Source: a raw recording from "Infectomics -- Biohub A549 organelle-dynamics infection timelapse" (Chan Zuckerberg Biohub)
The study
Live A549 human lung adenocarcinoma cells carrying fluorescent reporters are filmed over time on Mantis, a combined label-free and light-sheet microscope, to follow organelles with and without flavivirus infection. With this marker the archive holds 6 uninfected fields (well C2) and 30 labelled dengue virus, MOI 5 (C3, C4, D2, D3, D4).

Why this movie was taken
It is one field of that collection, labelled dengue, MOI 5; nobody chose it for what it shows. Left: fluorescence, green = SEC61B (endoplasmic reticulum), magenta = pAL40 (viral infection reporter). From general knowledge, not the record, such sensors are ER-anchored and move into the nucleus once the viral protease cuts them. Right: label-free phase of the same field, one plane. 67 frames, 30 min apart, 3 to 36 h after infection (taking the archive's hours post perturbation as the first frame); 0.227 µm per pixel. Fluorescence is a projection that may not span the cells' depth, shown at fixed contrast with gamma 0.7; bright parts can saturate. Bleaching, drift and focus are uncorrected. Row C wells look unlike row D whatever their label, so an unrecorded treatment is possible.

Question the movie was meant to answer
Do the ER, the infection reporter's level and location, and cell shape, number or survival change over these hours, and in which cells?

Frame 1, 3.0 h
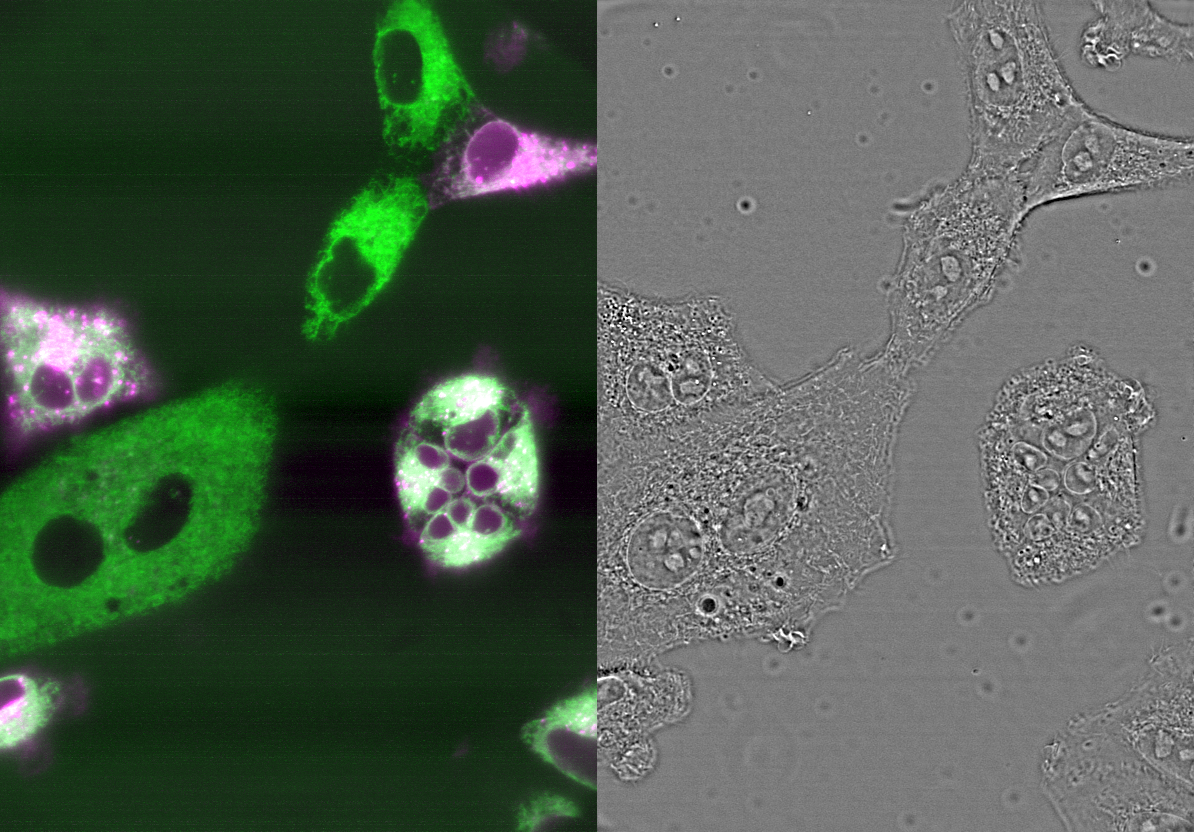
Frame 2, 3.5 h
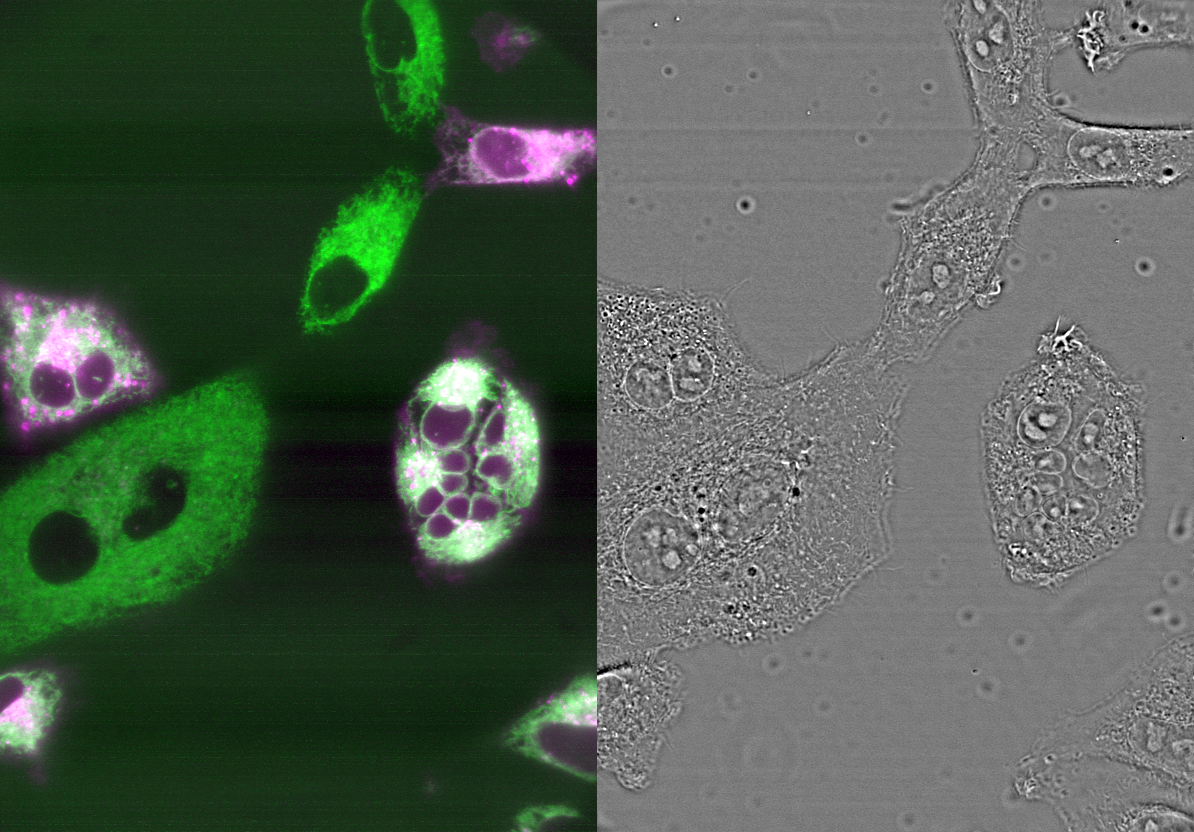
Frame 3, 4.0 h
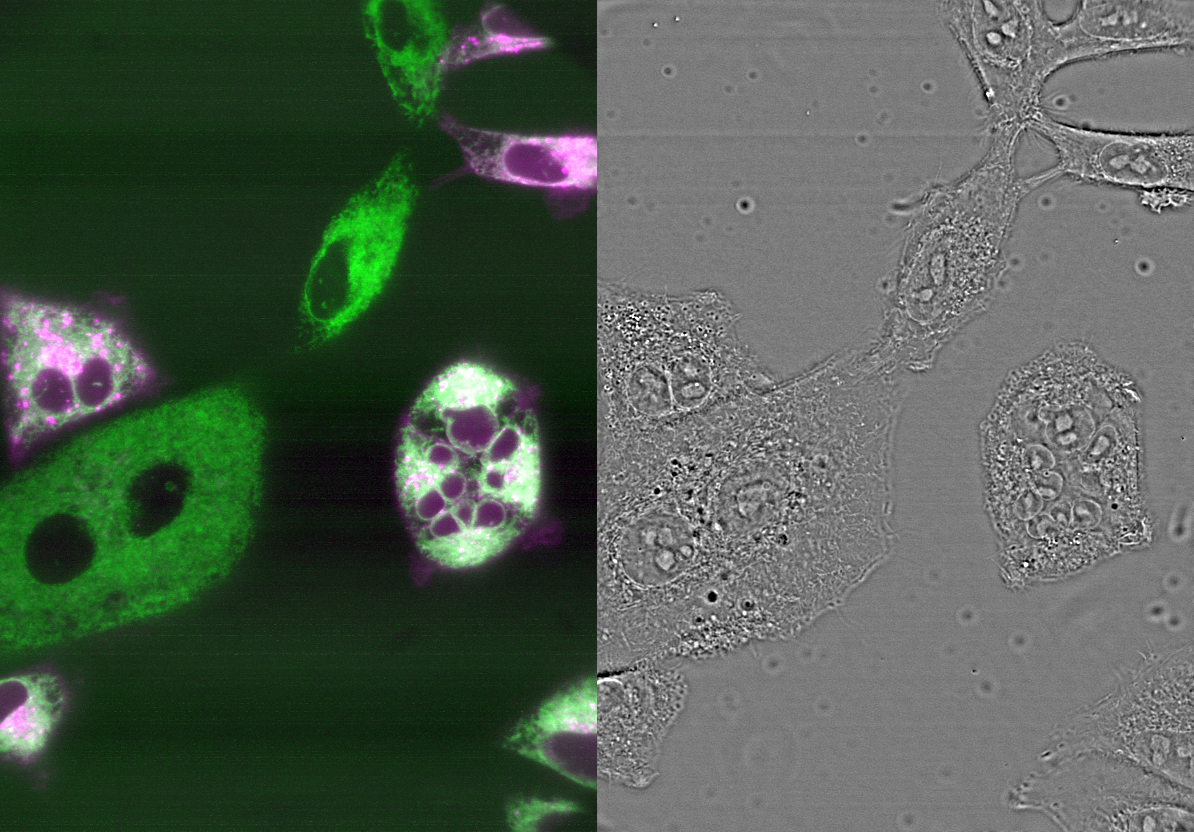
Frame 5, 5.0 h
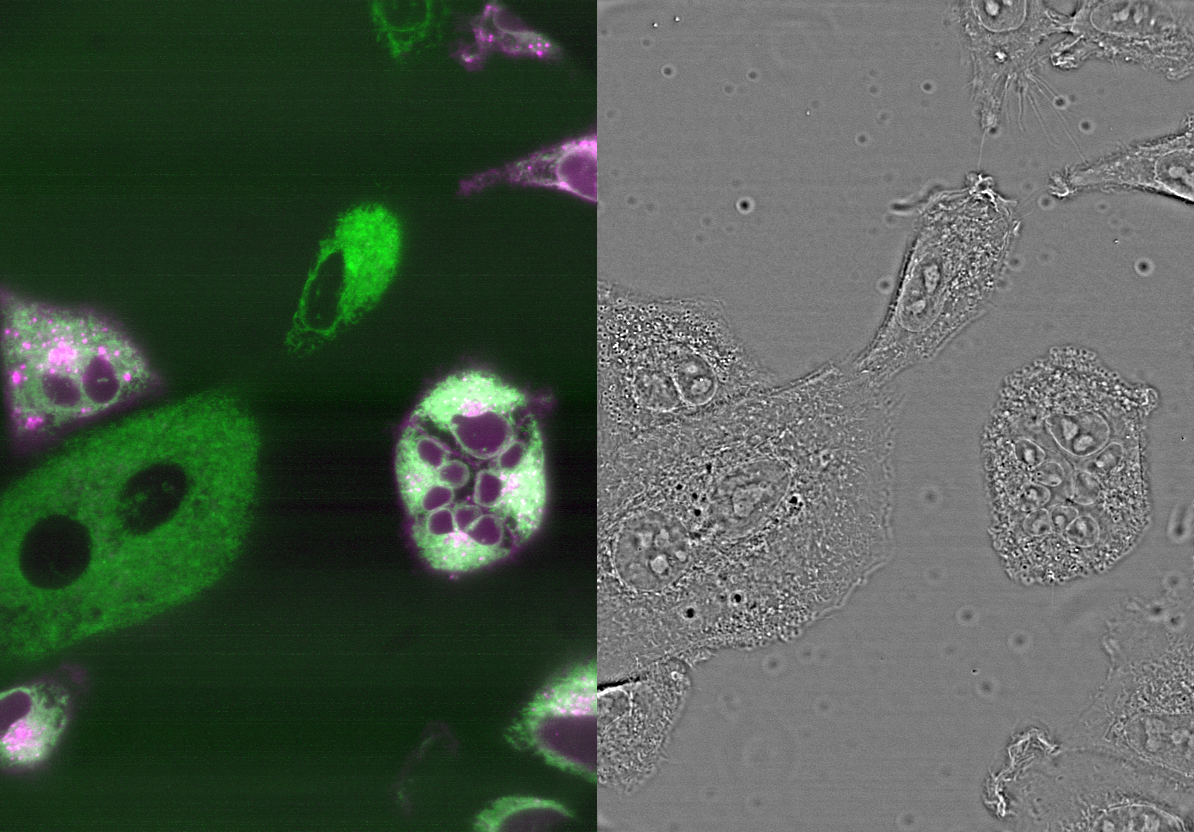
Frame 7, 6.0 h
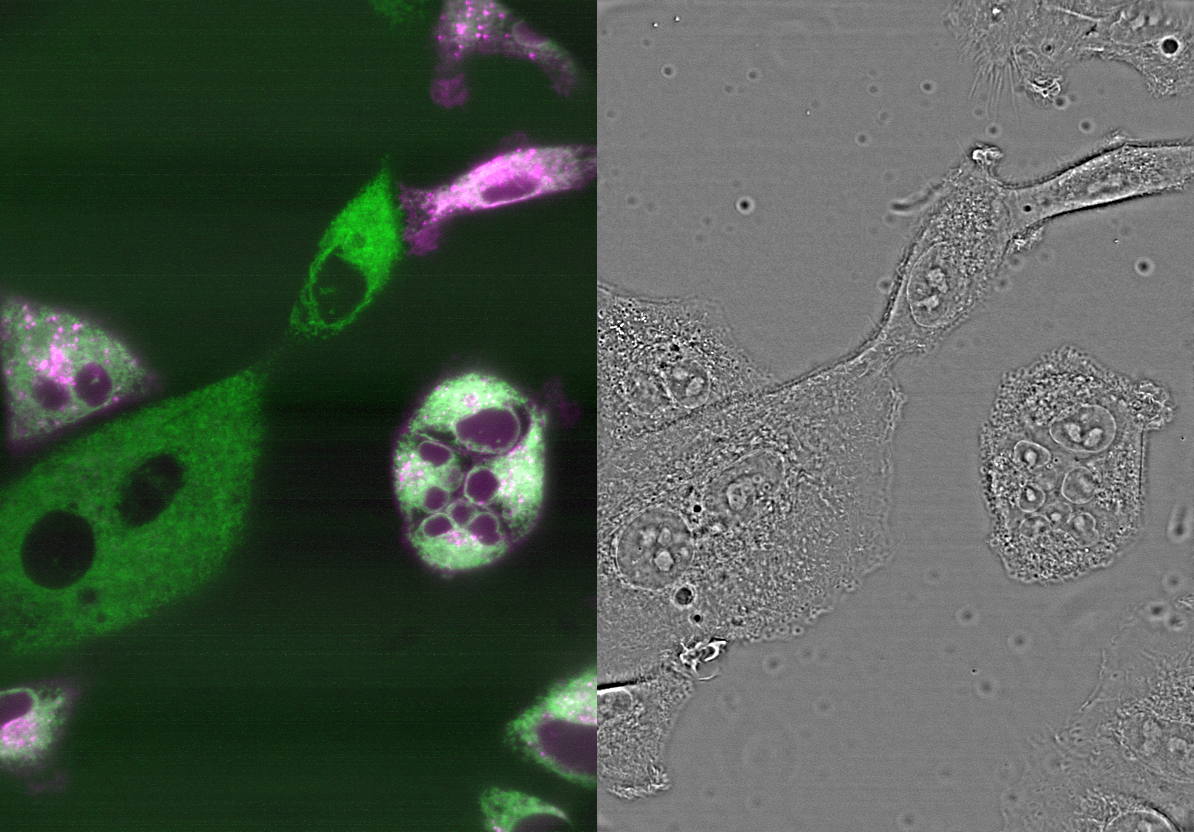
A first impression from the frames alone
Multilobed or multinucleate cells show fewer, larger nuclear compartments during interphase, then divide. Seen: at 3 h the tight group holds many small SEC61B-lined nuclear compartments. By 9-10 h the two lowest cells have three or so each, by 15-21.5 h about one large and one small each, and at 27.5-28 h both cells enter mitosis. No mitosis of these two cells is seen in between, so the consolidation appears to occur within interphase. Inference: lobes joined by thin bridges may inflate and merge, or separate micronuclei may fuse through ER-continuous membranes. Interphase fusion of nuclear compartments is not routine. Overlap in projection and lobes moving out of the imaged depth could mimic it.

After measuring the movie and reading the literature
Walls between nuclear lobes open without cell division
In two neighbouring lung cancer cells whose nucleus appeared as three chambers, the wall between two chambers disappeared from view without a cell division, leaving one large and one small chamber, most likely because a deeply folded nucleus unfolded, though this cause was not tested.

First, what is missing. The favoured cause, unfolding of one continuous nucleus, needs z-stacks, photobleaching or a lamin label, and none exists here. The one substitute test came out against it: nuclei known to be single reached a barrier of only 0.37, short of the 0.75-0.95 walls in question. The event was counted in 2 of 2 cells of one movie and in 0 of 5 other movies.

What is seen. Early in the movie the two lowest cells of a tight group each show three SEC61B-lined chambers around a magenta-rich zone. By 13.5 h each shows two, one large and one small, and they divide at about 28 h. I inspected every frame between and saw no rounding or division. So the first reader is right, although the change per cell is from three to two.

The middle cell is the strong case. The ER barrier between its two lobes fell from 0.75-0.84 at 6.5-8 h, to 0.25 at 8.5 h and 0.05 at 9 h, while the wall to the third chamber stayed above 1. The joined area matched the parts, 54.6 against 54.3 square micrometres, and phase showed two outlines becoming one around two nucleoli.

The lowest cell is weaker. Its barrier was 0.95 in one frame, then moved between 0.21 and 0.56 before reaching 0.06 at 13.5 h. Several frames are blurred, its control wall dropped as low as 0.47, and its area rose by about 29 percent. A shift in depth or the partial projection could have produced much of this; it is a poor account of the middle cell, where phase agrees.

Unfolding is favoured, by inference, from partial septa and a leftover spur, and from analogy: a newborn nucleus in an uninfected field has a cleft that smooths within an hour, and daughters of the middle cell begin with one nucleus that then lobes. Two pairs of chambers in other wells kept full walls, so loss is not the rule. Fusion in the middle cell is less likely but not excluded. A role for virus or unrecorded treatment was not tested; the reporter does not fill these nuclei as it does in D3.

No source paper exists. The nearest work opened, PMC13672370, shows single nuclei becoming indented after mitotic slippage; PMC10308086 describes folds smoothing on spreading, and PMC9957731 reports nuclear fusion in giant cancer cells. What remains new is a half-hourly record of such a wall being lost within one interphase, clear in one cell and probable in a second.

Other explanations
1. Fusion of two separate compartments in interphase, about 15%. For: near-complete wall then loss, area conserved in the middle cell. Against: partial septa and spur; 2 of 2 pairs in other wells kept full walls, though these may be a different kind of cell; HeLa micronuclei mostly persist or rejoin at mitosis (PMC9968706).
2. Projection or change of focal depth, about 15%, and more likely for the lowest cell than the middle one. For: the projection may not span the depth, the lowest cell blurs at frames 17-21, its area is not conserved and its control barrier falls to 0.47. Against for the middle cell: phase agrees, the loss lasts from frame 13 to at least 26, and the third-lobe wall stays above 1.
3. Unseen mitosis: not supported; no rounding in any 30-min frame before 50.
4. Virus effect: untested; the reporter shows no nuclear filling in these cells, unlike D3, but row C may carry an unrecorded treatment.

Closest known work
Nearest opened: PMC13672370 (keyword passages): RPE-1 nuclei after mitotic slippage become microtubule-indented early in G1. Same: one nucleus deeply deformed after mitotic exit. Differs: induced tetraploid cells, H2B label, deformation arising and not walls opening. Left as new: a half-hourly record of a chamber-dividing wall being lost within one interphase in 2 cells, cause open.
PMC12669695 (opened, passages): Aurora A inhibition bends chromosome sets around NuMA-rich poles, giving misshapen nuclei. Differs: inhibitor-induced; no recovery described in passages read.
PMC10308086 (opened, passages): excess lamina area stored in folds that smooth as cells spread. Same proposed mechanism; differs: model and wrinkles, not chamber-dividing folds.
PMC9957731 (opened, passages): live imaging of polyploid giant cancer cells reporting nuclear fusion. Closest to the fusion rival; differs: ovarian cancer organoids, fusion after failed division or decellularization.
PMC9968706 (opened, passages): HeLa micronuclei persist 74.7-88.9% or reincorporate 10.8-24.3%, stated as during mitosis.
PMC7502055 and PMC13327547: not opened, abstracts only.

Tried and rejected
Lobed daughters as a control for 'one nucleus that looks divided': maximum barrier 0.37, with blur and hand-placed seeds; did not support my reading. Automatic compartment counting: picks up ER-poor gaps and loses blurred compartments, so counts were made by eye on overlays. C2_0006 as an uninfected repeat: a two-compartment cell, but its nuclei leave focus after frame 17. C2_0008: too few cells. D3 and C4 pairs as repeats: neither merged. Last literature search refused, none left.

